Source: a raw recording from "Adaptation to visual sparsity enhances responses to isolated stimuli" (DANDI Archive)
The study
The authors use two-photon imaging of genetically targeted neurons in the motion-vision pathways of the Drosophila optic lobe to ask how they adapt to stimulus sparsity, that is, whether contrast changes are rare and isolated or dense.

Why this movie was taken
It is one of many recordings of different cell types made while living, head-fixed flies viewed light and dark patterns; nobody chose it for what it shows, and it may be uneventful. L5 lamina neurons (ON, or brightening, pathway) express GCaMP6f (R21A05AD; R31H09DBD split driver), brighter when calcium rises. Female, 2-7 days old; one optic lobe plane. Top: fluorescence. Bottom: difference from each pixel's median in the clip (grey none, white brighter, black dimmer). The clip is one minute, starting 2.4 min into a 15 min recording: 195 frames, each averaging 4 raw frames, about 0.31 s apart at the stated 13 frames/s (the file also carries a conflicting rate of 3). Background was subtracted per frame and the image smoothed. Stimulus identity and times are not recorded; scale is not given, and the picture may be rotated or mirrored. Structures are not labelled. Speckle is photon noise; paired black and white edges may be tissue motion, faint stripes stray stimulus light; bleaching is not corrected.

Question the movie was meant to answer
Does calcium in L5 neurons change during this minute of the visual experiment, and if so, when, where and in which direction?

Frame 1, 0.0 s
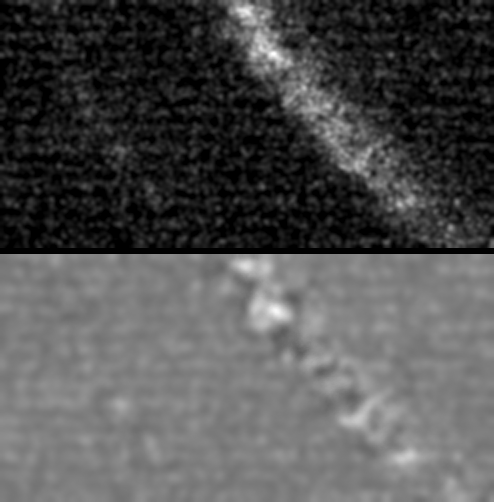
L5 neurons are lamina monopolar cells, one per visual column, so side by side they form a map of what the eye sees. From other work, each sends an axon into the medulla and branches in an outer layer (M1/M2) and in M5. They do not get their main drive directly from photoreceptors; much of it comes from L1 (PMC10942767), which hyperpolarizes to light and releases glutamate that is thought to inhibit its targets, alongside GABAergic routes (PMC6845231). A brightening probably therefore relieves L5 of inhibition, its calcium rises, and it passes an ON signal to medulla neurons that feed motion detection. The experiment asks whether that response depends on how sparse or dense contrast changes are.

Here GCaMP6f fills one continuous oblique band, probably the stacked terminals of many neighbouring columns in one medulla layer; a faint parallel row of spots may be the second layer. Summed along the whole band, fluorescence is about 23% above its one-minute median, so calcium is probably raised across many columns. The two brightest patches and the darker gaps do not show that particular columns are more active, because the terminals are displaced along the layer from their usual position. A single frame cannot tell a stimulus response from spontaneous activity, or exclude a focus shift.

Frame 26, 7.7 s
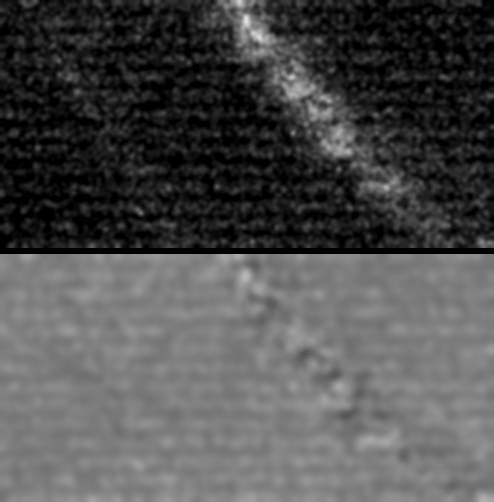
The L5 terminals do not hold a steady calcium level: they rise together and fall back at least twice in this interval. Summed along the row, fluorescence flickers between 15% below and 16% above its median in the first second, sits slightly below it from 2.2 to 4.6 s, jumps within one sample to 39% above at 4.9 s, and subsides unevenly by 6.5 s. A second jump to 33% above comes at 6.8 s and has faded by 7.7 s. Columns from one end of the row to the other change together, and the faint second row brightens at both times. A rise within 0.3 s and a fall over about a second fit brief calcium entry followed by GCaMP6f decay, as if L1's inhibition lifted briefly over much of the eye.

The terminals also slide along the layer by roughly one terminal width, most clearly from 4.3 to 5.8 s, which makes the paired bright and dark patches. Sliding does not explain the summed gains: at 6.8 s the terminals are back near their usual position and still brighter. Photon noise in the background, which follows stray light, dips just before both jumps, so a brief dimming of the display may have preceded them. A focus change remains possible.

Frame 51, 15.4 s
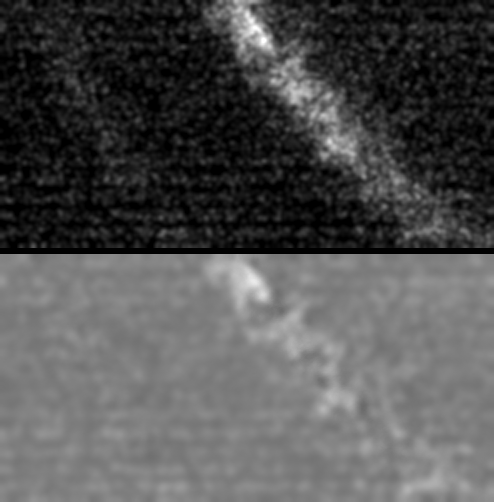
The L5 terminals raise their calcium together four times in this interval, each time briefly. The row reaches about 30% above its median at 9.5 s, 38% at 11.1 to 11.4 s, and 39% at 14.2 s after starting up at 13.8 s. By 15.1 s it is slightly below median again, and at 15.4 s it jumps to 29% above, so the last two are separate calcium entries. Between rises the row sits near or up to 12% below median.

All stretches of the row gain at 9.5, 11.1 and 14.2 s; at 15.4 s the gain is strongest in the terminals at the brighter end. Each rise takes one or two samples, and the completed falls take up to about a second. A brief, shared release from L1 inhibition would fit, and the uneven spacing, roughly 1.5 to 3 s, would need irregular events rather than a regular flash. The terminals slide along the layer around 10.2 s, while the row is fading, so sliding does not produce the gains; they are almost in place at 9.5 s and from 13.8 to 15.4 s. Background photon noise dips clearly just before 11.1 s, which may mark a display event, but the other rises have weaker dips. The cause is still not proven.

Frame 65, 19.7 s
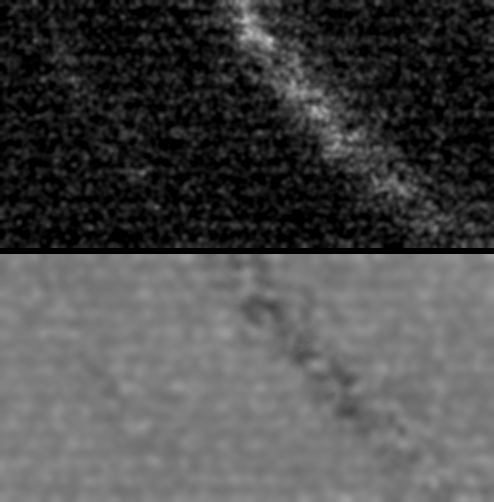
The L5 terminals end one shared calcium rise abruptly and make another short one. The row peaks at 46% above its median at 15.7 s and is still 42% above at 16.0 s, now including columns toward the dimmer end, with the second row brighter too. It falls to 6% by 16.3 s and about 10% below by 16.6 s. A fall that fast is compatible with GCaMP6f decay after calcium entry stops, as if L1 inhibition had returned across many columns.

From 16.6 to 18.2 s the row stays 6 to 10% below median. At 18.8 s it jumps to 29% above, more strongly toward the brighter end, and the second row brightens with it; by 19.4 s the gain is gone. Background photon noise dips at 18.5 s, just before the jump, so a brief dimming of the display may have preceded it. Sideways tissue movement at 16.6 to 16.9 s makes one flank of the row bright and the other dark, but the summed signal has already fallen. At 19.7 s the row is 18% below median, its lowest here. This could be renewed inhibition or slight defocus, and it is only somewhat deeper than the low level between rises.

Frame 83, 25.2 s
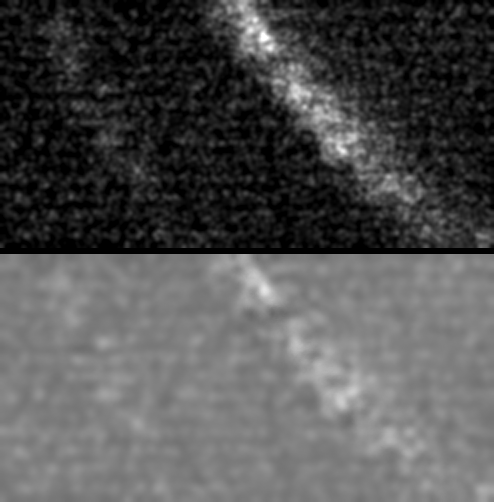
The L5 terminals stay at a low calcium level for about five seconds, then rise together. From 20.0 to 24.9 s every sample of the row lies 5 to 14% below its median, so the dimming at 19.7 s now looks like the start of this low state rather than a separate bout of inhibition. The low state persists while the tissue moves, sideways at 20.6 s and along the layer from 22.5 to 23.4 s, so such movement does not by itself create shared rises.

Between 24.9 and 25.2 s, one sample apart, the row jumps from 14% below to 33% above median. All stretches gain with few dark partners, and the faint second row brightens at least as much in proportion. If both rows are arbors of the same L5 cells, calcium is probably entering throughout their axons, as expected if L1 inhibition lifts across many columns. The preceding gap is over six seconds, whereas several earlier rises came 1.5 to 3 s apart, so a regularly repeating full-field brightening is unlikely. A focus shift could also brighten both rows, and this rise so far rests on one sample.

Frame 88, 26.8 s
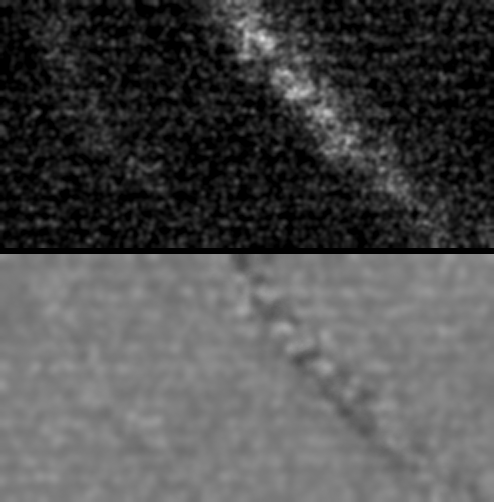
The L5 terminals lose their shared calcium gain within about a second. The row is 33% above median at 25.2 s, 12% above at 25.5 s, about 3% below by 25.8 s and 9% below by 26.2 s. The faint second row fades too. A decline in steps across consecutive samples is what GCaMP6f decay would give once calcium entry stops, probably as L1 inhibition returns or a transient ON response ends, though a slow drift in focus could look similar.

Since the row was still low at 24.9 s, calcium entry here was probably confined to a few tenths of a second, and the time above median was less than a second. Some earlier rises held their peak for one or two more samples, so the shared events vary in duration as well as in spacing.

From 26.2 to 26.8 s calcium stays about 10% below median, the same level as before the rise. The dark edge along one flank at 26.8 s, with small bright patches beside it, is probably mostly tissue shift rather than new inhibition.

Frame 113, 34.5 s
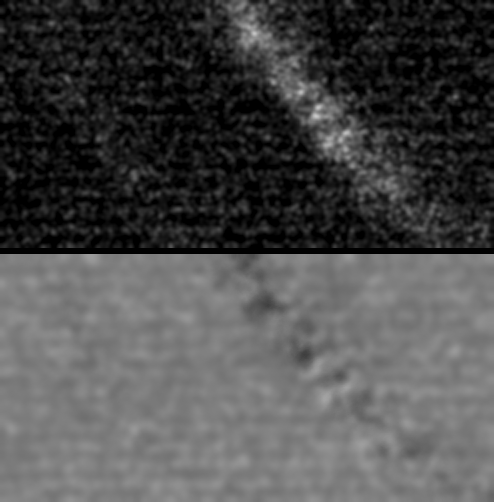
The L5 terminals make five shared calcium rises in this interval, more closely spaced than before. The row jumps to 27% above its median at 27.4 s and stays 16 to 22% above until 28.3 s, then is 11% below by 28.9 s. Shorter rises follow at 29.8 s (22%), 31.1 s (25%), 32.0 s (20%) and 33.2 s (18%), each fading within about 0.9 s, and after 33.8 s the row stays about 12% below median. Each fall fits GCaMP6f decay after calcium entry stops, probably as L1 inhibition returns across many columns.

The rises are about 1 to 2.5 s apart and take one or two samples to develop, and stretches along the whole row take part. The later four are smaller than the first, so responses may weaken when events crowd together, but each rise is small and the order of events is unknown. Irregular contrast changes or spontaneous shared fluctuation fit better than a regular flash. Background photon noise dips just before 27.4 s, which may mark a brief dimming of the display. The bright and dark columns at 30.8 s come while the summed row is low, so they are probably displaced terminals rather than column-specific activity.

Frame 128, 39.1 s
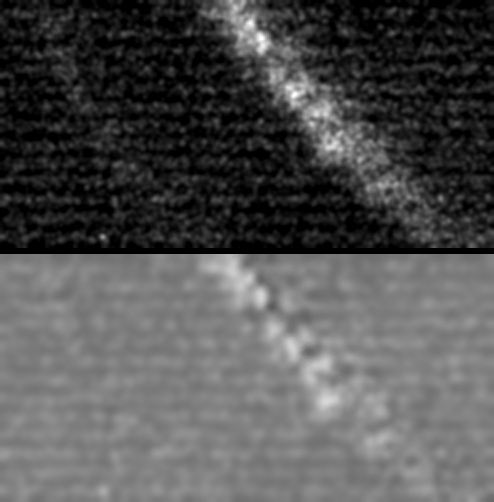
The L5 terminals hold low calcium for over four seconds, then rise together. The row lies 11 to 16% below its median from 34.5 to 35.4 s and creeps back toward it, reaching 1% below at 38.8 s. Shared input was probably weak through this stretch, or L1 inhibition persisted. Paired bright and dark flanks at 36.0 to 38.2 s are mostly tissue shift, not column-specific activity.

Between 38.8 and 39.1 s the row jumps to 31% above median, in every stretch along its length. Dark patches along one flank show that displacement contributes to the pattern, but the summed gain needs more light from the terminals themselves. The second row gains about 15%, which is within its sample-to-sample noise, so calcium entry there is neither supported nor excluded.

Horizontal striping is also clear across the background at 39.1 s, but it was just as strong at 37.2 s while calcium stayed low. The stripes therefore do not mark this ON response, even if they are stray stimulus light. One raised sample leaves focus change possible.

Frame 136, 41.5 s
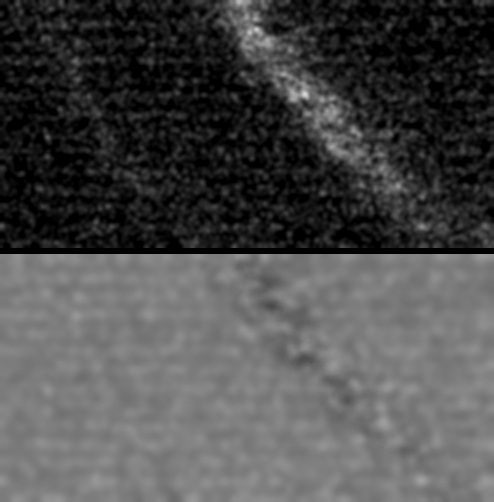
The L5 terminals make two closely spaced calcium rises and then drop back to a low level together. The row stays 21 to 30% above median at 39.4 and 39.7 s, so the rise at 39.1 s did not rest on one stray sample. It falls to 6% at 40.0 s, jumps to 26% at 40.3 s, and is still 16% above at 40.6 s. By 40.9 s it is about 6% below median, and at 41.5 s 10% below with few bright partners. The final fall over about a second fits GCaMP6f decay, probably as L1 inhibition returns or a transient ON response ends.

The dip at 40.0 s probably separates two brief calcium entries: the terminals are close to their usual position in that sample, so displacement does not explain it, though a passing focus change could. The interval between the two onsets, about 1.2 s, is like the tightest spacing seen earlier. The second row changes within its noise, so calcium entry there remains unproven. Strong striping is gone by 39.4 s while terminals are still raised, so it does not follow their calcium.

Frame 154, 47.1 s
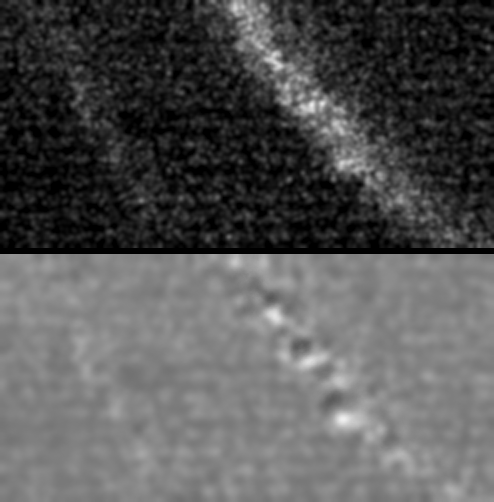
The L5 terminals stay near or below median for about five seconds, then raise their calcium together. The row sits within a few percent of its median from 42.2 to 44.9 s, a little above the low level at 41.5 s, so calcium or focus shifts slightly without a sharp rise. The terminals slide along the layer from 43.7 s, and the bright and dark patches at 44.3 to 45.2 s mostly reflect that. From 45.8 to 46.8 s the row is about 14% below median, which could be stronger L1 inhibition or slight defocus.

Between 46.8 and 47.1 s the row jumps to 20% above median. Dark gaps alternate with bright patches because the terminals are displaced along the layer, but they were displaced just as far at 46.8 s, when the row was dim, so displacement does not produce the gain. Every stretch brightens, and spots in the second row brighten too, so calcium entry throughout the axon regains some support, as at 25.2 s. Lifted L1 inhibition across many columns would fit. A focus change could also brighten both rows, and this rise so far rests on one sample.

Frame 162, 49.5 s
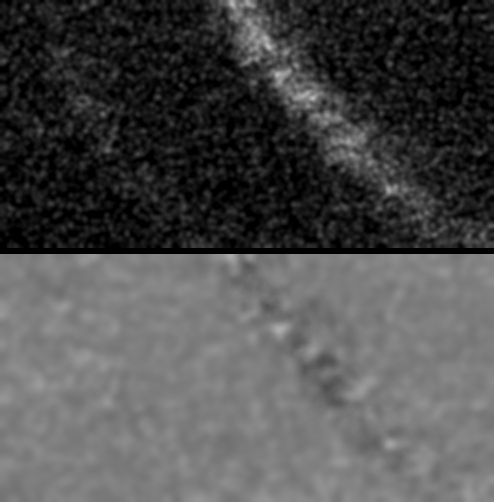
The L5 terminals finish one shared calcium rise and make a second, stronger one about a second later. The gain at 47.1 s fades to 6% above median by 47.4 s and 1% by 48.0 s. The terminals stay displaced along the layer throughout, so the alternating bright and dark patches persist while the summed signal falls; this was a real decline in brightness, not terminals sliding back. Between 48.0 and 48.3 s the row jumps to 36% above median with few dark partners, and the second row brightens. It remains 31% above at 48.6 s, then falls to 8% below by 49.2 s and stays low at 49.5 s.

A rise within one sample and a fall over about 0.6 to 0.9 s fit brief calcium entry followed by GCaMP6f decay, probably as L1 inhibition lifts and returns across many columns. Background photon noise dips at 48.0 s, just before the jump, so a brief dimming of the display may have preceded it. A passing focus change could also lift both rows. Scattered bright spots at 49.5 s are probably displaced terminals rather than column-specific activity.

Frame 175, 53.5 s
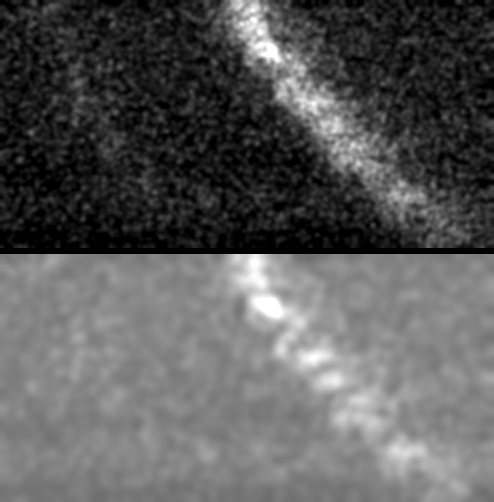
The L5 terminals make one more brief shared rise, fall back for about two seconds, then raise their calcium together more strongly than at any earlier moment. The row jumps to 22% above its median at 50.2 s and 28% at 50.5 s, with the second row brighter at 50.2 s, and is below median by 51.1 s. From 51.1 to 52.9 s it stays 8 to 16% below; the terminals slide along the layer, making bright and dark pairs.

At 53.2 s the row is 23% above median and at 53.5 s 73% above, in every visible stretch. Sideways movement cannot explain that, so L1 inhibition has probably lifted across many columns. The second row rises too, by about half in this noisy single sample.

The stray-light pattern changes at the same moment: the fine, regular horizontal stripes present since the start vanish at 53.2 s and broad, uneven bands replace them. The display has therefore probably switched to a different stimulus, and the L5 rise starts within one sample of that switch. Stray light can add only a little to the row, since the bands are some 10 to 20 units against a row gain of over 100. This ties the rise to vision better than any earlier one, without identifying the stimulus.

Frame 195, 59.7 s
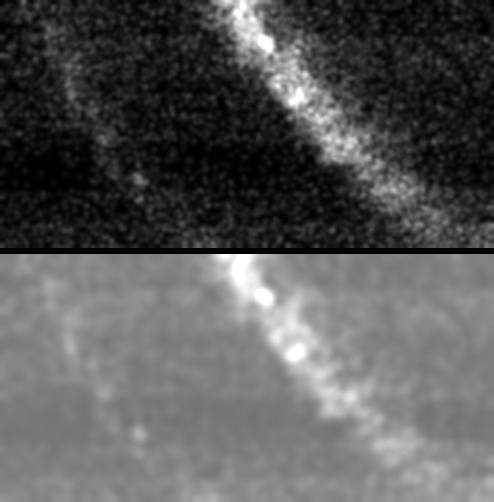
The L5 terminals hold raised calcium for at least six seconds, the longest shared rise in this minute. The row is 46 to 92% above its median in every sample from 53.8 to 59.7 s, with dips at 54.5 and 55.4 s that recover within a sample, and is slightly higher at the end than at the start.

GCaMP6f left to decay after one brief entry would have faded within about a second, so calcium is probably still entering. The new broad stray-light bands continue throughout and change from sample to sample, so the display is probably presenting a stimulus with large, frequent luminance changes. Such changes could renew L5 calcium before it decays; the dips and quick recoveries would fit. A maintained higher luminance is another possibility, since L1 carries a sustained luminance signal as well as contrast (PMC8967382). A change in the fly's behavioural state cannot be excluded.

The second row is also raised, to about twice its low level on average, much like the main row, supporting calcium entry throughout the axons. The terminals slide along the layer from 55.4 to 58.5 s and back, yet the gain stays the same, which argues against movement as the cause. A lasting focus shift is less likely but possible. Bleaching cannot explain a late gain.

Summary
L5 neurons form a columnar map. From other work, light hyperpolarizes L1 and probably relieves L5 of glutamatergic inhibition; L5 calcium rises and an ON signal passes into the medulla. Here GCaMP6f marks one strong row of terminals, probably one medulla layer, and a faint parallel row, probably a second arbor layer of the same cells.

Until 53 s the terminals sat near or slightly below their median, with about 18 brief shared rises of roughly 20 to 45% above it. They came irregularly: near 5, 7, 9.5, 11, 14, 15.5, 19, 25, 27, 30, 31, 32, 33, 39, 40, 47, 48 and 50 s, with quiet gaps of about six seconds. Most rose in one or two samples and faded within about a second, compatible with brief calcium entry and GCaMP6f decay. From 53.2 s to the end nearly every column was raised, typically by 70 to 90%, implying continuing or repeatedly renewed calcium entry. Tissue movement slid the terminals along the layer, so the early column-specific reading is not secure, but the summed signal did not depend on that sliding.

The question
The movie largely answers it. L5 calcium changes, mainly upward and together across neighbouring columns, in brief rises and then in one sustained rise from 53.2 s. Displacement and bleaching do not explain either, and the same gain is seen with the terminals displaced or in place; brief focus changes are less firmly excluded. The low states are mostly the level between rises, so a true fall below resting calcium is not shown.

Stimulus times are not recorded, but stray light gives two indirect links. The fine background striping, steady until then, is replaced at 53.2 s by broad, changing bands, and L5 rises at that sample, so the display probably switched. Also, averaged over the brief rises, background photon noise dips in the sample just before onset, as if the display dimmed briefly first; single dips are weak and some rises lack one. Vision therefore probably drives much of the activity, but the stimulus is unidentified and adaptation to sparsity is not tested.

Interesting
1. Brief, irregular rises give way to a sustained one as the stray light goes from nearly steady to strongly fluctuating. This could be a change from rare to dense contrast events, with calcium renewed before it decays, or a change in mean luminance or behavioural state. I am confident of the timing, moderately so that the display switched, and unsure of its content. Stimulus logs and walking records would decide.

2. The average dip in stray light before the brief rises suggests that L5 responds as the display recovers from a short dimming, as an ON cell should. A delayed response to the dimming itself would look the same at 0.3 s sampling. Confidence is moderate for the link, low for its sign. Separate light and dark flashes imaged faster, with a photodiode, would test it.

3. The two rows change in proportion: about 1.5 times their low level in the brief rises and twice in the late one. This favours calcium entering both arbors alike, although the faint row is noisy in single samples. The stronger late gain toward the brighter end is also largely proportional to resting brightness, so columns need not differ in response. Confidence is moderate; imaging both layers in single labelled L5 cells would test it.

